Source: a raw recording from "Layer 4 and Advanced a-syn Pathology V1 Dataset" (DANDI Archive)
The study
Alpha-synuclein preformed fibrils, which seed Lewy-like aggregates, were injected into mouse primary visual cortex (V1). Neuronal calcium was imaged there in vivo, in layer 4 (Scnn1a-Cre:GCaMP8s mice, 3-6 months after injection) and at advanced pathology (Thy1-jRGECO1a mice, 11-13 months).

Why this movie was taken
It is one of many recordings, not chosen for what it shows, and may be uneventful. It is a spontaneous activity run in live Scnn1a-Cre:GCaMP8s mouse 1004 at 4 months; the file does not say whether it got fibrils or was a control. Two-photon imaging shows GCaMP8s, targeted mainly to layer 4 excitatory neurons; it brightens when they fire and does not label aggregates. Left: fluorescence, fixed contrast. Right: same field, dF/F above each pixel's 30th percentile in this clip, 0% (black) to +52% (white); fine speckle is noise, embossed edges are tissue motion, and dim pixels are damped. Raw rate 10 Hz, 4 frames averaged, so 0.4 s per movie frame; 150 frames, 0-59.6 s, excerpted from a 3000-frame run (raw frames 713-1312). Frames were rigidly aligned (largest shift 1 px), downsized and smoothed; bleaching is uncorrected. Scale not recorded; the view may be rotated or mirrored.

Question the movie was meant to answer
Which neurons in the field change in fluorescence without a set stimulus, when, how often, and do any change together?

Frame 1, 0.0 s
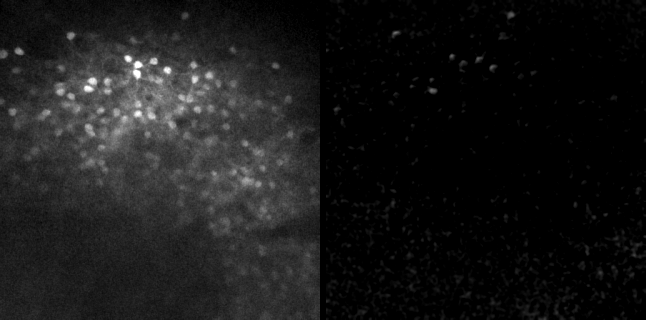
These are layer 4 excitatory neurons of mouse V1, the cells that receive much of the visual thalamus's input, excite one another through local recurrent synapses and pass activity on to layer 2/3. When one fires, voltage-gated channels admit calcium, which binds GCaMP8s and brightens the soma; the signal then falls as calcium is cleared. Without a set stimulus, activity can still come from thalamic drive, recurrent excitation and changes in arousal. Alpha-synuclein normally works at presynaptic terminals, so seeded aggregates could plausibly alter this traffic, but this animal's treatment is unknown and the sensor cannot show aggregates. The recording therefore asks who fires, how often, and whether cells fire together.

At this moment the population is near its quiet baseline. Dozens of somata are visible amid diffuse fluorescence, probably from neurites and out-of-focus cells, yet only a few, mostly in the brightest cluster, sit weakly above their own baseline. These may be small calcium elevations or the tails of earlier ones, though the crescent outlines of some fit slight tissue movement. The brightest somata are not necessarily the most active, because expression and focal depth also set brightness. The large dim region has few resolvable cells, so its silence is uninformative.

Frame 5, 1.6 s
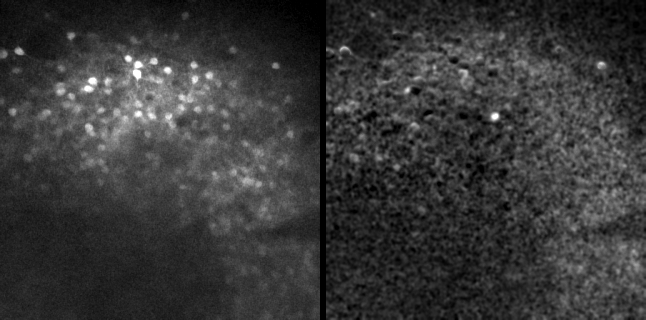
The layer is leaving its quiet state, with one neuron firing clearly and a diffuse rise spreading through the tissue around it. A soma just below the brightest cluster goes from baseline to a strong GCaMP8s signal within one 0.4 s frame at 1.6 s. It has no matching dark edge, so a brief burst of spikes is more likely than displacement. A soma at the far side of the field has been modestly raised since 1.2 s and one inside the cluster from 0.4 to 1.2 s, both weaker candidates.

The diffuse signal rises briefly on one side at 0.4 s, fades, then stands about 14% above its baseline by 1.6 s, even in the cell-poor region. Paired bright and dark edges show slight tissue movement, but the bright somata keep their contrast against their surroundings, so loss of focus explains the rise poorly. Axons and dendrites carrying shared input probably supply most of it: in layer 2/3 of V1 neuropil signals are coherent over at least 200 µm [PMC5519560], and jGCaMP8 sensors report neuropil strongly [PMC10060165]. Synchronous firing among somata is not yet shown.

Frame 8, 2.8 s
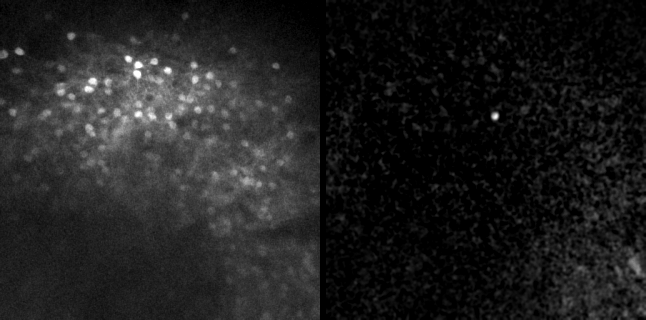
The single active neuron keeps its calcium high while the rest of the layer returns toward baseline. Its soma stays strongly raised through 2.8 s, dimming slightly by 2.4 s and then holding. GCaMP8s usually decays within about a second of a brief burst, so this neuron is probably still spiking at intervals, though a large calcium load that clears slowly could look similar. Its neighbours stay quiet, so nothing here suggests that it has recruited them.

The diffuse rise mostly collapses within one frame at 2.0 s, so the layer as a whole was stirred for only about a second. So fast a fall suits brief activity in thin neurites, where calcium transients are particularly rapid [PMC10060165], although the paired edges around somata go with it and movement may have contributed. The far-side soma fades by 2.4 s, after either a weak burst or a displacement. Only the tissue at the far edge of the field, beyond the second cell group, stays weakly raised with a small brighter patch, perhaps local neurite activity or a cell slightly out of focus.

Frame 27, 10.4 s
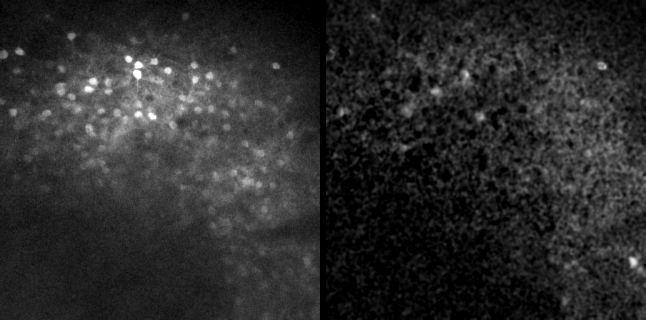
A scattered subset of layer 4 neurons becomes active together, falls quiet, then partly returns. The first active neuron peaks at 3.2 s and stays raised to 4.8 s, and by 4.4 s a soma beside it is active too. That overlap need not be recruitment, because other cells rise within the same second: somata in the brightest cluster and to either side, the far-side soma, and an isolated soma beyond the cluster's edge, whose fluorescence roughly doubles by 5.2 s. Thin processes brighten around the bright-cluster somata at 4.4-5.2 s, probably dendrites filling with calcium. Compact signals in such separated cells favour spiking from shared thalamic or recurrent input.

By 6.4 s nearly all have dimmed. A diffuse rise at 7.2 s briefly brings several back, the isolated soma included, and 8.0 s is quiet. At 10.4 s several of the same cells rise again, more weakly, including the far-side soma, which makes firing likelier there. The diffuse signal returns around the labelled cells while the cell-poor region hardly changes, which fits neurite activity better than a focus shift.

Separately, the far-edge patch becomes a compact, probably somatic signal by 8.8 s and persists, so local firing there is now likelier.

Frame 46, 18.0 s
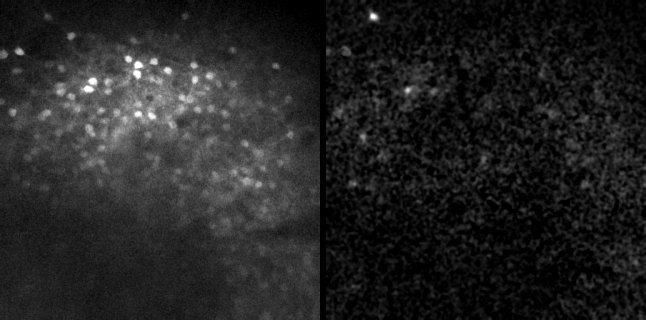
Layer 4 activity now looks less like one population event and more like a few neurons on separate schedules, crossed by brief shared rises. The clearest is the isolated soma beyond the edge of the brightest group: it roughly doubles at 13.2 s, falls by 14.0 s, wavers until about 16 s, then stays strongly raised from 16.4 to 18.0 s, when most of the layer is quiet. Its waxing and waning suggests repeated bursts that recharge its calcium, rather than one slow decay.

The event at 10.4 s has nearly vanished by 11.6 s. At 13.2 s the isolated soma's burst coincides with several cells on the same flank and with a diffuse rise of more than 10% across the field, as a brief shared input would produce. At 16.4-16.8 s the far-side soma and one beside the brightest cluster rise together for a third time, as they did near 5 and 10.4 s, probably through common input. By 18.0 s the far-side soma is quiet, while another near the cluster, also raised at 12.8 s, is active.

The far-edge cell fades gradually from 11.6 s, consistent with its firing having ended.

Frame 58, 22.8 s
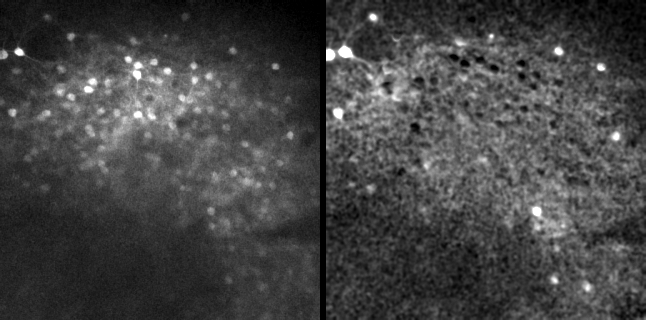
A scattered set of layer 4 neurons builds into the strongest shared activation so far. By 22.0 s, with the diffuse signal low, several compact somata are already raised, including the isolated cell, which had nearly faded at 20.4 s. At 22.8 s about a dozen are active, on both sides of the field, and a pair at its near edge brightens intensely. Shared thalamic or recurrent input, perhaps with arousal, could recruit such separated cells. Thin processes appear beside that pair, probably dendrites filling with calcium as spikes spread back into them.

The diffuse signal surges at 18.4-19.2, 20.8-21.2 and 22.8 s, reaching about 20% above baseline. The tissue does shift in this stretch, and at 20.0 s the bright somata dim by several per cent, yet the diffuse signal is then at its lowest, so the two come apart. At 22.8 s most cluster somata brighten too and look dark only against the larger rise around them. Shared activity in axons and dendrites probably drives these surges, though movement may distort single cells.

Near the second group, one neuron is active by 18.8 s and still weakly raised when its immediate neighbour joins at 21.2 s and then overtakes it; a lag above 2 s argues against direct recruitment.

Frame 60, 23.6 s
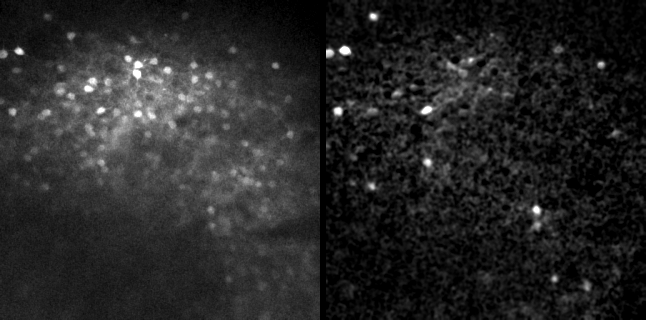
The shared activation outlasts the diffuse surge, but its membership changes. By 23.6 s the diffuse signal has fallen from about 20% to about 6% above baseline, while several compact signals survive: the near-edge pair, two other somata on that side and the neuron beside the second group. Their persistence supports real firing, with continued spikes or slow calcium clearance holding the signal up. A quicker fall in the neuropil is expected, since calcium transients are particularly rapid in thin axons and dendrites [PMC10060165].

The far-side somata separate: one has vanished by 23.2 s, as after a brief burst, while two others weaken but remain visible. The processes beside the pair also vanish while its somata stay bright; fast clearance in thin dendrites could do this, and so could a small shift of focus.

New cells join late. One below the brightest cluster, quiet at 23.2 s, jumps to a strong signal at 23.6 s, and another beyond it climbs across both frames. Staggered onsets suggest a short window of shared excitability, probably thalamic or recurrent, rather than one synchronous volley.

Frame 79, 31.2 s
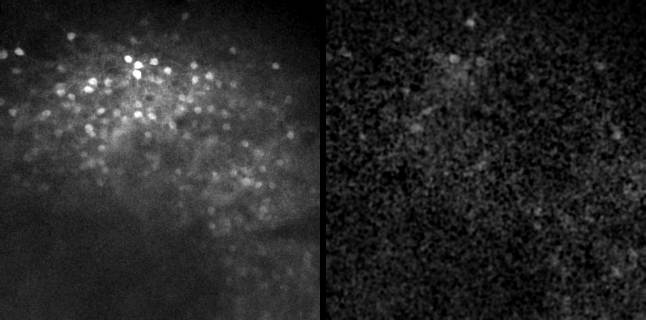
The shared activation gains its last members, then winds down cell by cell, and layer 4 is almost back at baseline by 31.2 s. At 24.0 s another soma on the near flank turns strong and one far-side soma rebounds. The left-over active cells then separate: the second-group neuron dims in steps, while one of the near-edge pair falls at 24.8 s, is strong again by 25.6-26.0 s and fades slowly until 30.0 s. A neuron on the near flank, beyond the brightest cluster, peaks at 26.0 s, when a soma next to it is also raised. GCaMP8s should clear sooner after one burst, so these cells probably kept spiking, and my "short window" of excitability was longer for a few of them.

At 28.4-28.8 s weaker signals appear in other somata around the cluster and one on the far side, and that flank pair and the two second-group neighbours rise again together, weakly; most are gone by 30.0 s. A soma at another edge of the brightest group instead begins a modest, lasting rise. Fading shared drive, inhibition or spike adaptation could end the episode, but the sensor cannot separate them.

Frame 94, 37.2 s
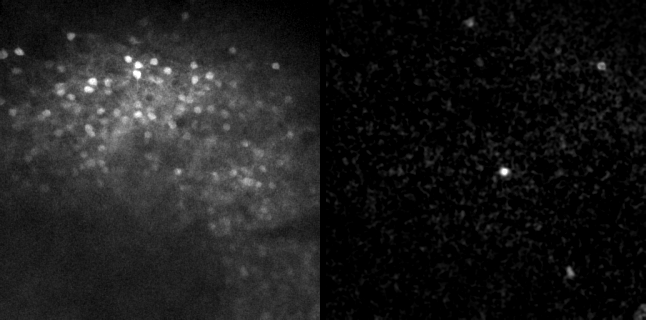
Layer 4 stays mostly quiet but passes through a brief local co-activation, then a strong burst in one neuron. By 34.4 s several separate somata on one flank of the brightest cluster are raised together; most are weak or gone by 35.2 s and quiet by 36.0 s. Shared local or thalamic input could produce this small, short-lived group. The diffuse signal is only a few per cent up at 34.4 s, and the compact signals are well above it. A weaker rise in the brightest cluster at 33.2 s is less secure.

At 37.2 s a neuron between the two cell groups, silent at 36.0 s and first visible at 36.8 s, is intensely active and plainly brighter in raw fluorescence. With the diffuse signal low and its neighbours quiet, it probably fired a spike burst, with no sign of local recruitment. Two distant somata are weakly raised too, one of them since about 36.4 s, too little by themselves to establish coupling.

A soma at the outer edge of the brightest group stays modestly raised for much of this interval, strongest near 33.2 s, probably through repeated low-rate spiking. It is not the isolated cell that burst earlier, which remains at baseline.

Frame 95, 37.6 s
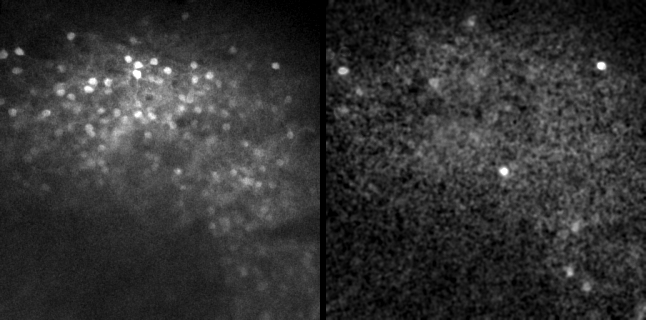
Several widely separated layer 4 neurons are now active within about 0.8 s of one another, so the lone burst at 37.2 s looks like the first strong part of a small shared episode. The neuron between the two cell groups keeps its calcium high. One of the two distant somata that were only weakly raised climbs to a very strong signal; it is the far-side soma that took part in earlier shared rises. Another on the opposite flank goes from near baseline to strong, brightening in raw fluorescence too. My earlier judgement that the distant rises were too small to suggest coupling needs softening.

The other distant soma holds its weak signal while a nearby cell joins it. The first neuron's immediate surroundings show no comparable soma, so common thalamic or recurrent input is likelier than spread from it.

The diffuse signal rises too, by about 10% even in the cell-poor region, while the bright somata keep their contrast. Axons and dendrites activated by the same shared input probably produce this, rather than a focus shift.

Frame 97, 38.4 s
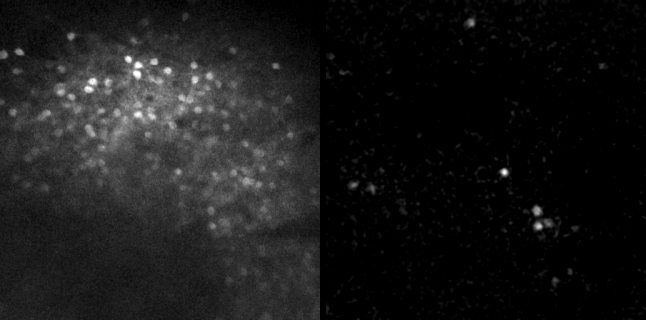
The episode shifts to other layer 4 neurons as some of its first members fall silent. By 38.0 s a compact trio of somata at the second group's border with the cell-poor region is active, two of them strongly, and a separate pair on the opposite flank rises in the same frame. The trio's two strong members and the flank pair also fired during the large activation at 22-26 s, so these four may share an input or be linked. The trio lies fairly near the neuron that began the episode, so local recruitment is not easily dismissed. But the trio lags that neuron's onset by about 1.2 s, far longer than a synaptic delay, and the distant pair joins simultaneously, so staggered shared drive still fits better.

The two strong outlying somata fade differently: one declines over two frames, as after a brief burst, while the other vanishes by 38.0 s beside a motion edge, leaving its event less secure. By 38.4 s the diffuse signal has collapsed and the pair has weakened. The first neuron and the trio remain raised, supporting real firing with continued spikes or slow calcium clearance.

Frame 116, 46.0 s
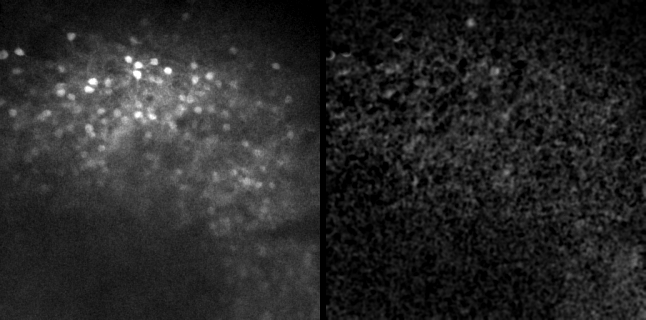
The episode ends at different speeds in different layer 4 neurons, and only weak, scattered activity follows. The border trio has largely faded by 39.6 s, as after brief bursts, while the neuron that began the episode stays clearly raised at 39.6 s and visible at 40.8 s. That is about 4 s of elevated calcium, so it probably kept spiking rather than merely clearing one load.

It brightens again at 41.2 s together with a soma below the brightest cluster and, weakly, cells on the near flank. By 42.4 s it is near baseline, but at 43.6 s it and the same soma below the cluster rise modestly once more, with the far-side soma weaker still. Small shared inputs could explain both, though without the earlier strength. One bright-cluster neuron is weakly raised on and off from 42.4 to 46.0 s, and two others on the cluster's flank appear at 44.8 s.

The diffuse signal rises by several per cent at 40.8 and 46.0 s, even in the cell-poor region, while few somata become active. Crescent edges at 46.0 s show slight movement, but the bright somata keep their contrast, so weak shared activity in neurites is at least as likely as a focus shift.

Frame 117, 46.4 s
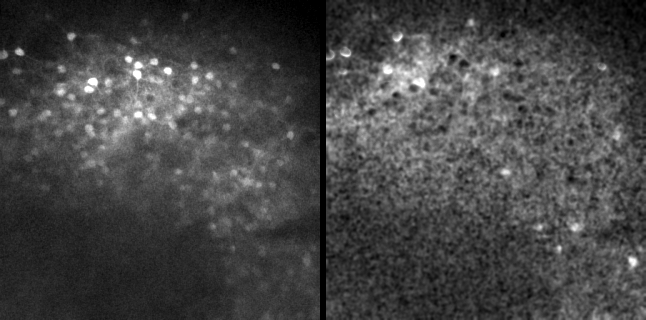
A diffuse surge sweeps layer 4 abruptly, and a few neurons are probably firing through it. Within one 0.4 s frame the diffuse signal climbs to about 20% above baseline, by a similar fraction even in the cell-poor region, and thin processes emerge around the brightest cluster. The bright somata rise as well and keep their contrast; those that look dark are only outshone by the larger rise around them. Synchronous activity in axons and dendrites, driven by shared thalamic or recurrent input or a change in arousal, explains this better than a focus shift. Crescents on some somata show that the tissue also moved slightly.

Compact signals appear beside the bright cluster's most intense pair, between the two cell groups, at the second group's border and near its far edge; the far-edge one had only a diffuse rise at 46.0 s. The member of the intense pair that brightens abuts a dark spot, so displacement may contribute there. The patch of raised neuropil between it and its neighbour could be neurite activity or an out-of-focus cell. The bright-cluster neuron already weakly raised strengthens. Only persistence after the surge would support coordinated spiking.

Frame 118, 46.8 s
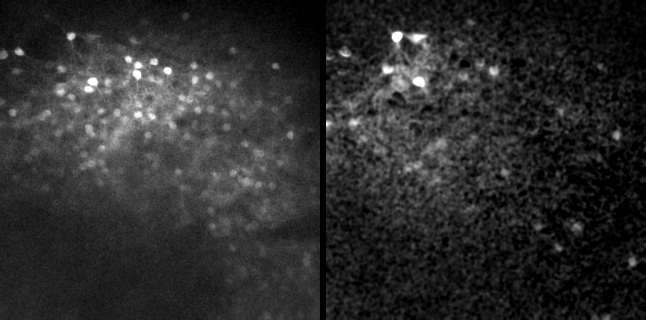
A small group of layer 4 neurons is firing strongly around the brightest cluster as the diffuse surge subsides, so some coordinated spiking probably accompanied it. By 46.8 s the diffuse signal has more than halved, but one member of the intense pair is stronger and now compact without its abutting dark spot, making my displacement reading for it less likely. An outlying soma on the same flank turns from a crescent into a full, intense signal, with an elongated patch beside it, either another cell or a thick process. The neuron between them stays raised, and a weaker one appears farther out on that flank.

Thin processes run from the outlying soma toward the cluster, possibly dendrites filling with calcium, though a few dark somata show that some shift remains. Neuropil stays raised mainly around these cells, which fits neurites of the active group outlasting the field-wide rise.

The second group's border cells and the far-edge cell persist but dim, as after brief firing or partial loss of focus. Shared thalamic or recurrent drive, perhaps linked to arousal or the slight movement, could recruit both sides.

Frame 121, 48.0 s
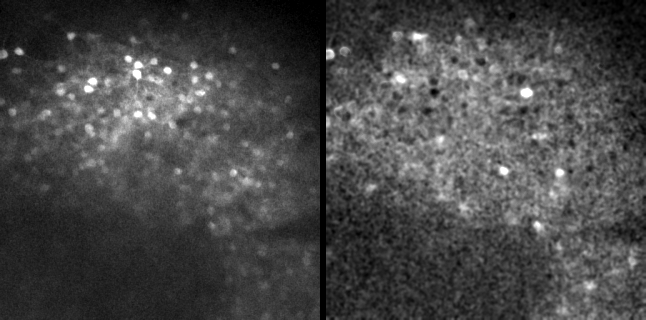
Activity passes from the neurons around the brightest cluster to a different, widely spaced set of layer 4 neurons. By 47.2 s the outlying soma and the active member of the intense pair have dimmed sharply, and the pair member is at baseline by 47.6 s, as after brief bursts whose calcium is cleared quickly.

A second-group neuron then rises strongly at 47.6 s and holds. The soma between the groups, which opened the episode at 37.2 s and has been weakly raised since 46.4 s, strengthens by 48.0 s, when a neuron on the far flank of the brightest cluster jumps from baseline to intense activity and brightens in raw fluorescence. A border cell also strengthens. Their staggered onsets and wide spacing fit shared thalamic or recurrent drive better than direct spread from one cell.

The diffuse signal returns from 47.6 s and passes 20% at 48.0 s, even in the cell-poor region almost as strongly. Most bright somata rise with it and keep their contrast, so a second wave of shared neurite activity is likelier than a focus shift. The elongated patch dims and returns while the adjoining soma keeps fading, so my process interpretation is weaker: it may be a separate cell.

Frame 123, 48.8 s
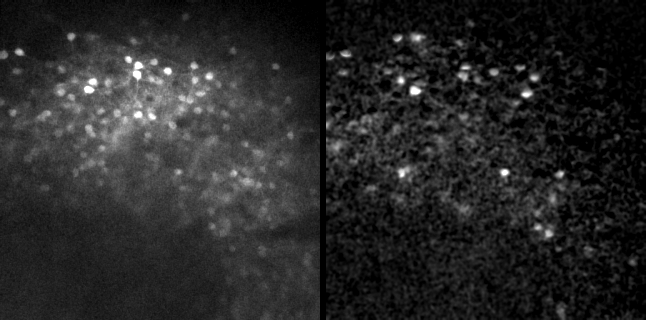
The shared episode peaks at 48.4 s, with about a dozen layer 4 neurons active, and is winding down by 48.8 s, when tissue movement obscures the brightest cluster. The soma between the two groups stays strongly raised through 48.8 s, after the diffuse signal has fallen steeply, so continued spiking or slow calcium clearance is likely there. The second-group neuron fades steadily over both frames, as after a brief burst. The soma below the cluster on its outer flank, weakly active with the between-group neuron at 41.2 and 43.6 s, rises strongly again within one frame at 48.4 s, which may reflect a shared input. At the border, a neighbour joins the cell already active, too late to look like a direct synaptic relay.

By 48.8 s several cluster somata brighten together as flattened caps or crescents, including the far-flank neuron, just as the earlier dark ones recover. Displacement explains this better than a volley. The intense pair's other member, weakly raised at 48.4 s, becomes strong and fairly full, so it may really be firing, but needs to persist.

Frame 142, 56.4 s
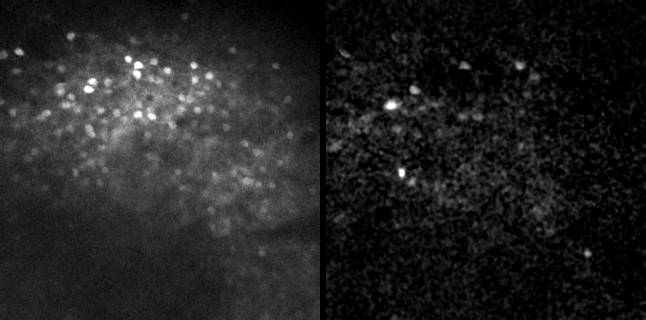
Layer 4 falls nearly silent, stirs briefly at 52.0 s, then fires more strongly on the outer flank of the brightest cluster. The previous episode has largely faded by 50.0 s, and the crescents left on many somata until 51.2 s mark displaced tissue, with almost no diffuse rise. At 52.0 s the diffuse signal rises by about 12% as a border cell of the second group fires strongly; another soma below the cluster and a neuron beyond the second group rise more weakly. The first two mostly fade by 53.2 s, whereas the neuron beyond the second group stays modestly raised.

The neuron below the cluster that fired at 48.4 s is weakly raised again at 54.0 s, strong at 55.2 s and still strong at 56.4 s, probably from renewed spiking. The pair member and, more intensely, a soma just below it join at 55.2 s. At 56.0 s a different soma farther out becomes intense, with thin processes beside it, probably its dendrites; by 56.4 s the pair member has weakened and the soma below it is nearly gone. Shared drive with staggered thresholds could explain this turnover, but so could local recurrent input. Diffuse rises at 55.2 and 56.0 s leave soma contrast unchanged, so neurite activity probably contributes to them.

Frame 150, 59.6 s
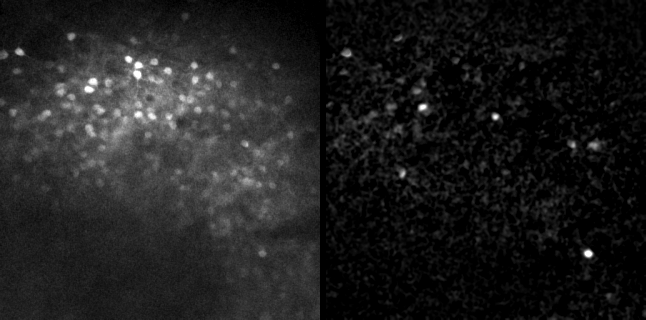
Layer 4 lets one small episode die away, then begins another in a different set of neurons just as the clip ends. The two strongly active cells on the brightest cluster's outer flank hold through 56.8 s, dim by 57.6 s and are nearly silent by 58.4 s, as expected when spiking stops and calcium is cleared.

At 58.8 s a soma on the cluster's side facing the second group jumps from background to intense. It is the neuron that fired alone at 1.6 s, showing no strong signal in the nearly 54 s since its first bout ended. At 59.2 s two cells near the second group stand out, and the neuron beyond that group climbs from weak to very strong, brightening in raw fluorescence. The cluster neuron that burst at 55.2 s follows, moderate at 59.2 s and strong at 59.6 s. The diffuse rise at 59.2 s is small and collapses by 59.6 s while these compact signals persist, so focus shift alone is unlikely.

Their wide spacing again favours shared thalamic or recurrent drive, reaching even the neuron beyond the second group, which had stayed modestly raised since 52.0 s.

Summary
Layer 4 excitatory neurons receive thalamic input and excite one another; spiking raises their calcium and brightens GCaMP8s. Without a set stimulus, this population stayed mostly quiet, with sparse firing gathered into small episodes whose members changed within seconds. One neuron fired alone at 1.6 s, then scattered cells rose together around 4.4-5.2 s, at 13.2 s, and weakly at 10.4 and 16.8 s. A larger activation at 21.6-26.0 s, with about a dozen cells at its height, wound down until about 31 s. After a brief local group at 34.4 s, one neuron's burst at 36.8-37.2 s opened an episode of widely separated cells lasting to about 40 s. Another, nearly as large, began with a diffuse surge at 46.4 s and peaked at 48.4 s. Smaller groups fired at 52.0, 55.2-56.4 and 58.8-59.6 s. Shared thalamic or recurrent drive, perhaps varying with arousal, probably explains these episodes. Diffuse surges of up to about 20% rose by similar fractions across the field without blurring somata, so they probably report shared activity in axons and dendrites more than focus shift.

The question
The movie answers this partly. Scattered somata clearly change, with examples at 18.0, 37.6, 46.8 and 59.6 s. Strong signals mostly last 0.4-2 s, a few over 3 s. Most active neurons show one or a few in the minute, and many visible somata show none. An isolated soma bursts repeatedly up to 26 s (near 5, 13, 17 and 22 s) and then stops; a far-side soma joins about six shared rises; the neuron of 1.6 s fires again only at 58.8 s. Distant neurons do rise together, most convincingly at 22.8, 37.6-38.0, 48.0-48.4 and 59.2-59.6 s, usually staggered by a frame or more. Episodes recur roughly every 4-10 s. Some partners recur: two second-group neighbours and a pair on the opposite flank fired in the 22-26 s episode and again together at 38.0 s. One minute is too short to establish rates or stable partnerships, and slight movement makes weak or crescent-shaped signals unreliable. Nothing here bears on fibril effects.

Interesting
First, episodes change members over 0.4-2 s, much slower than a synaptic delay (36.8-38.4, 46.4-48.4 s). This could mean slow shared excitability with differing thresholds, or multi-step recurrent spread. I am moderately sure of the stagger, not its cause. Faster imaging, with thalamic axons recorded or silenced, would test it.

Second, some neurons hold calcium for over 3 s (between the groups, 36.8-40.8 s) while others fade within a frame or two. Prolonged spiking is likelier than slow clearance, with moderate confidence; differing calcium buffering is possible. Targeted patch recording during imaging would separate these, and comparing treated with control mice could test any pathology link.

Third, the diffuse signal and the number of active somata rise together, yet the diffuse signal falls sooner. The largest tissue shift, near 49.6 s, brings no surge. This suggests shared input reaching far more neurites than it drives somata to spike, as in the coherent neuropil of layer 2/3 [PMC5519560]. Confidence is moderate, since small axial movement is unmeasured. A calcium-independent reference fluorophore, with running and pupil records, would test it.

